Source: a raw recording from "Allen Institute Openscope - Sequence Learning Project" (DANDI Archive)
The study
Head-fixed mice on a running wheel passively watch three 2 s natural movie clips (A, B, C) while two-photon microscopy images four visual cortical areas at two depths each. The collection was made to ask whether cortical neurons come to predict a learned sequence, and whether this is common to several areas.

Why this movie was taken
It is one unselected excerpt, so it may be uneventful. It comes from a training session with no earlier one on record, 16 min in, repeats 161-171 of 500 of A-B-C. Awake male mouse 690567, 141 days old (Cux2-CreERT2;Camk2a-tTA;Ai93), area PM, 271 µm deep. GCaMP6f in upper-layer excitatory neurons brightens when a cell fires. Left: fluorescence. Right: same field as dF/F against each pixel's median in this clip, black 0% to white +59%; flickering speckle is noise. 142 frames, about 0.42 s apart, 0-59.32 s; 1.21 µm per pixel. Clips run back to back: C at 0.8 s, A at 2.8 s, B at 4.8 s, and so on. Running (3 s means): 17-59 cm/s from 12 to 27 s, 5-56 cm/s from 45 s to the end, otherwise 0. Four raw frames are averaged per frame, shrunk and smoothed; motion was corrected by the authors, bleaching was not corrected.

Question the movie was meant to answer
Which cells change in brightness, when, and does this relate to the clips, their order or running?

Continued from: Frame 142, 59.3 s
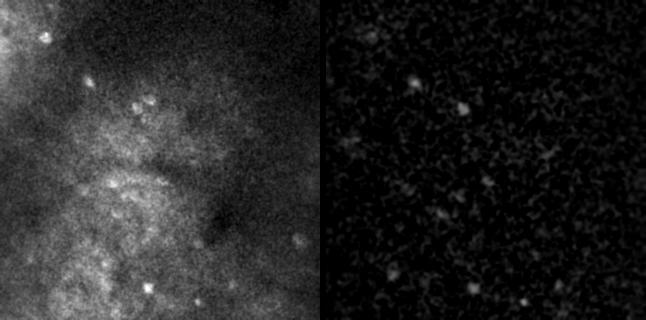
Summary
Excitatory neurons in this PM patch fired sparsely and in turn. Spikes let calcium in, GCaMP6f brightened, and most somata faded over about a second, while a few stayed bright for several seconds, probably through continued firing.

At rest (0-12 s), small groups alternated, and the same three cells fired together 1.3-1.4 s into A in two successive cycles (4.2 and 10.1 s). As running began, more neurons joined late in B (12.6 s), three stayed bright into C, and a dimmer group followed (13.9 s). During the first running window, two members of that group fired again in the next mid-C (20.2 s). In the second rest (27-45 s), often only one or two neurons were strongly active. In the second running window, single bursts alternated with groups in mid-C (50.1 s) and late B (54.3-54.7 s). The whole patch never switched on together.

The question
The movie answers it in part. Which cells brighten, and when, is clear. A link to the clips is also present. Of 30 neurons with at least three separate transients, about a third were locked to the 6 s clip cycle beyond chance, against at most about 3% when the same traces were folded at other periods. Examples are a lateral and central pair 1.0-1.5 s into C (13.9, 20.2, 50.1 s), an adjacent upper pair 1.3-1.4 s into A (4.2, 10.1, 46.3 s), and a bottom-edge cell across A-to-B (16.8, 23.1, 53.0, 58.9 s). Each response skipped many cycles, so locking is real but unreliable.

Order is not tested, because it never changes here: a late-B response cannot be separated from anticipation of C. Running's role is suggestive. On average 4.9 and 4.7 cells per frame were active in the running windows and 1.6 in the second rest, but 4.1 in the first, so state alone does not set activity. In PM, other work finds that running often goes with lower activity during stimuli (PMC8967903).

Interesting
First, the mid-C pair fired together in three of five running Cs and none of five at rest. Running may gate clip drive rather than raise all activity. The pairing is clear, the gating low confidence. Aligning all 500 repeats by clip phase and speed, with shuffled timing, would test it.

Second, clip locking appears in the same field three days later (rec_16015488), where nearly all cells with repeated transients were locked while the mouse ran almost throughout. A lower cell faintly active late in B here fired 1.3-1.6 s into B in five cycles there, so some tuning probably persists. More repeats, more running or stronger responses could explain the better locking; reordered clips would separate content from order.

Third, one upper neuron stayed raised from about 54 s to the end, while its long processes dimmed at 54.7 s and were gone by 55.5 s. Continued somatic firing with faster dendritic clearance could explain this. I am fairly sure of the long signal, less sure of the cause: sensor buffering or a focus shift could contribute. Faster volumetric imaging with cell-attached recording would test it.

